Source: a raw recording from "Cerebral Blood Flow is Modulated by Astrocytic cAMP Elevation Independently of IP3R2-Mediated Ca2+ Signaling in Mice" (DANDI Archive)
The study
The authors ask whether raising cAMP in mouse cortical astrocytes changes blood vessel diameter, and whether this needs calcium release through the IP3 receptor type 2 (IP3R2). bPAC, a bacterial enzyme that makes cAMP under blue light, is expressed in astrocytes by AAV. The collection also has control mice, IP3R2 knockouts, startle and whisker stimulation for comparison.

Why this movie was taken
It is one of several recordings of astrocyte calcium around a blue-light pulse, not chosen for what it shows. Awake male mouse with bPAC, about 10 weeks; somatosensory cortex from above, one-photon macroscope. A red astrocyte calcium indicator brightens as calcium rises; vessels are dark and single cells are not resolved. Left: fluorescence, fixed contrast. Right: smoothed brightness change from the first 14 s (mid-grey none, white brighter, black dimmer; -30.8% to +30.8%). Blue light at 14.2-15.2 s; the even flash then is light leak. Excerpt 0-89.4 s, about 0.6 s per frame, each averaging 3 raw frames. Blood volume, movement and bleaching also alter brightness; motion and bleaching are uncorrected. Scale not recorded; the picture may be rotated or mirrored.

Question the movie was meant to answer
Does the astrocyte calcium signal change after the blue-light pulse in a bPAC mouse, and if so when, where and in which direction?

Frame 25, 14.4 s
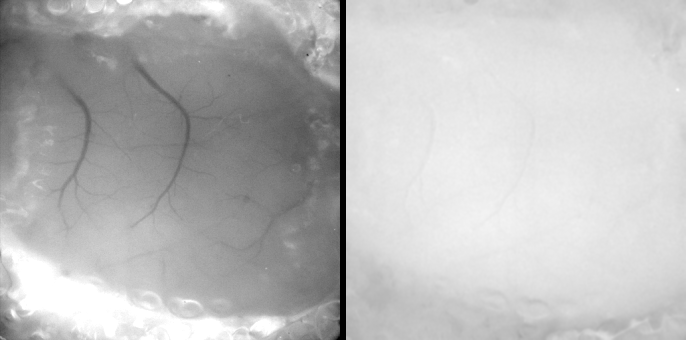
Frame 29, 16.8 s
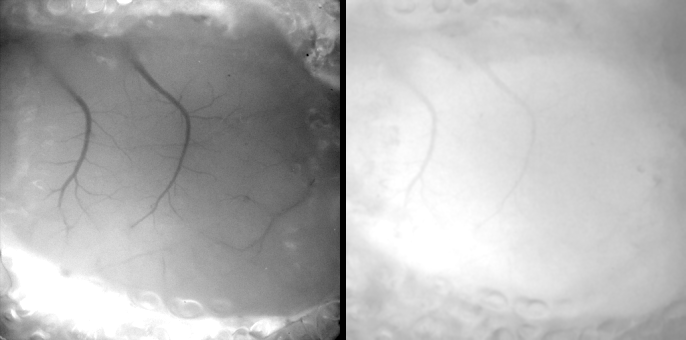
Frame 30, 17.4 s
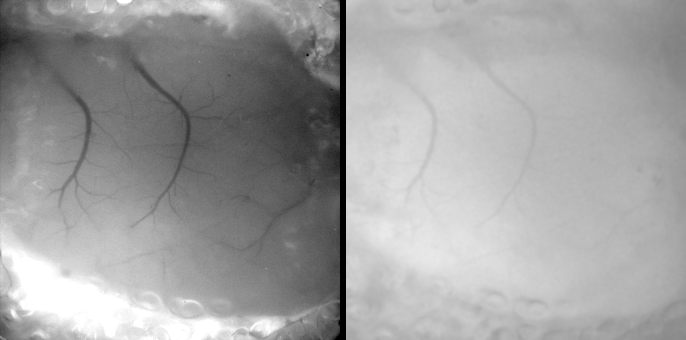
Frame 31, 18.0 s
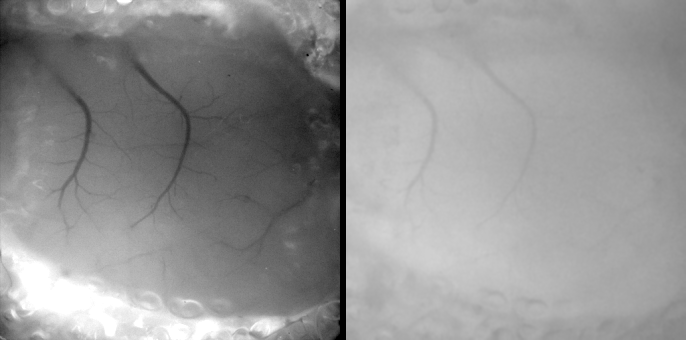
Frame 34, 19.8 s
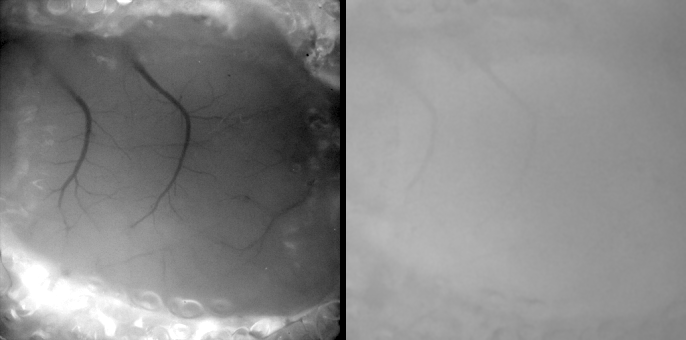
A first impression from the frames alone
Vessels become darkest against the tissue over a second after the tissue peak. Seen: vessel traces are thin and weak at 14.4-15.0 s, then distinct at 16.8-18.0 s while the tissue fades. The notes put strongest contrast at 17.4 s (about 25% and 35% above rest) and the tissue peak at 16.2 s. Known: a lumen without indicator should contrast most when the tissue is brightest. Inference: more light-absorbing blood arrives about 2-3 s after light onset, as in a brief hyperaemia, without firm widening. A direct effect of blue light on vessels or fading haze are alternatives.

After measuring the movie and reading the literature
Vessel shadows deepen as glowing brain tissue brightens
After a flash of blue light the brain tissue glows brighter and its unlabelled vessels stand out more in all five recordings of two treated mice, but the claimed one-second delay is clear in only two recordings of one mouse, and its cause cannot be told from this kind of movie.

No haemoglobin signal was recorded, so the test that the reader's inference needs cannot be run. A second test, whether contrast follows spontaneous brightening as it follows the pulse, came out against the simplest optical explanation.

What is seen: after the blue pulse, red astrocyte fluorescence rises and the unlabelled vessels stand out more, in 10 of 10 vessels from 5 of 5 recordings of two bPAC mice. The vessels do not darken; in the main movie they brighten by 26% while tissue brightens by 28%.

The delay is weaker. Absolute shadow depth peaks within one 0.6 s frame of tissue in 9 of 10 vessels. Depth divided by brightness peaks at 17.4 s in the main movie, 22% and 33% above rest, against 15% and 26% at the 16.2 s tissue peak, as the reader noted. That extra 7 points is equalled in 8-12% of quiet stretches, and shrinks if a constant background is subtracted. It persists without registration. Beyond the null it repeats only in movie 120, same mouse, with no stored pulse time; 122 does not show it, nor convincingly the second mouse. The control ratio also drifts upward until 17.4 s, without exceeding rest.

Two results favour something more than a lumen over brighter tissue. At equal tissue brightness the main movie's shadows are 10% and 15% deeper on the falling side (null sd 3.5 and 4.9). And contrast rises more steeply with evoked than with spontaneous brightening in 9 of 10 vessels (main: 1.90 and 2.17 against 0.02 and 0.22). Extra blood could do this; so could evoked light arising deeper or more locally, or opposing vessel changes during spontaneous arousal. The second mouse shows -7% to +3% equal-brightness excess, which speaks against a general delayed blood response.

Movement matters too: skull-edge contrast drops 5-6% at 15.6-16.2 s, which could weaken vessels just as tissue peaks. Averaging to 0.6 s leaves two samples across the delay.

I still favour a mainly optical cause, about 55%. A short hyperaemia without widening, about 28%, is possible and untested. The nearest opened paper, PMC12119086, already shows vessels acting as moving absorbers on fluorescence; PMC10487464 found astrocyte calcium rises without noticeable arteriole dilation. PMC4468581 and PMC5290324 make fast flow responses plausible. The source paper was not reachable. What would remain new is only a small timing residual in one mouse.

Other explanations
1. Brief increase in absorbing blood without widening (the reader's inference), about 28%. For: 10-15% equal-brightness excess in the main movie, 7-8% in 122 and 4-6% in 120, mostly within noise; evoked A-B slope steeper than spontaneous in 9 of 10 vessels. Against: flat width; -7% to +3% excess in the second mouse, whose depth peaks one frame before tissue; offset-dependent. Needed test, haemoglobin reflectance, cannot be run.

2. Motion or focus alone makes the delay, about 8%. For: 0.2 px shift and 5-6% lower skull-edge contrast at 15.6-16.2 s. Against: ratio lag survives without registration; 131 loses edge contrast without delay; edge contrast also depends on brightness.

3. Direct blue-light dilation, about 5%. For: published (PMC5290324); control ratio also drifts up 6 points by 17.4 s. Against: control ratio does not exceed rest, width flat; dose not stored and the one control had spontaneous activity just before the flash.

4. Light leak, about 4% as a full explanation. It hides vessels at 14.4-15.0 s but is gone by 15.6 s in the control (-0.8%).

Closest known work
Nearest: PMC12119086 (opened, passages). Vessels act as time-varying absorbers changing apparent fluorescence. Same: vessel shadow and haemodynamic confound. Differs: calcium-independent GFP in neurons, no bPAC. Left as new: only the small, inconsistent timing residual after astrocyte cAMP stimulation.

PMC10487464 (opened, passages): optogenetic Gq in astrocytes; calcium rose, arteriole diameter did not change noticeably. Same: blue light on astrocytes, mouse cortex, macroscope. Differs: Gq, plasma labelled.

PMC4468581 (opened, passages): astrocyte ChR2, flow onset 0.7 +/- 0.7 s. Same: fast response after astrocyte stimulation. Differs: ChR2, anaesthetised, flow measured.

PMC5290324 (opened, passages): blue light alone dilates arterioles. Differs: naive mice, diameter measured.

PMC6181368 (opened, passages): widefield jRGECO1a, weak vessel contrast with a red filter. Differs: neurons.

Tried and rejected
- Fixed pedestal as the whole explanation: rejected by the spontaneous-slope test.
- Widening: main-movie width flat within about 3%.
- Leak as whole cause: gone by 15.6 s in the control.
- Registration as source of the ratio lag: persists without it; it does shift the absolute depth peak by up to one frame.
- Saturation: none in the main measured region; 5% in 120 at 15.6 s.
- Best-lag fits (1.2-1.8 s in 123 and 122) favour a lag but drop early frames as lag grows, so are weak.
- Haze regression: flexible, not diagnostic.
- 131 and 130 as separate animals: rejected.
- Averaging 3 raw frames (0.6 s) and the 89 s excerpt cannot create the contrast rise, but leave about two samples to define the delay and one pulse per movie. The smoothed right-hand panel was not used for measurement.

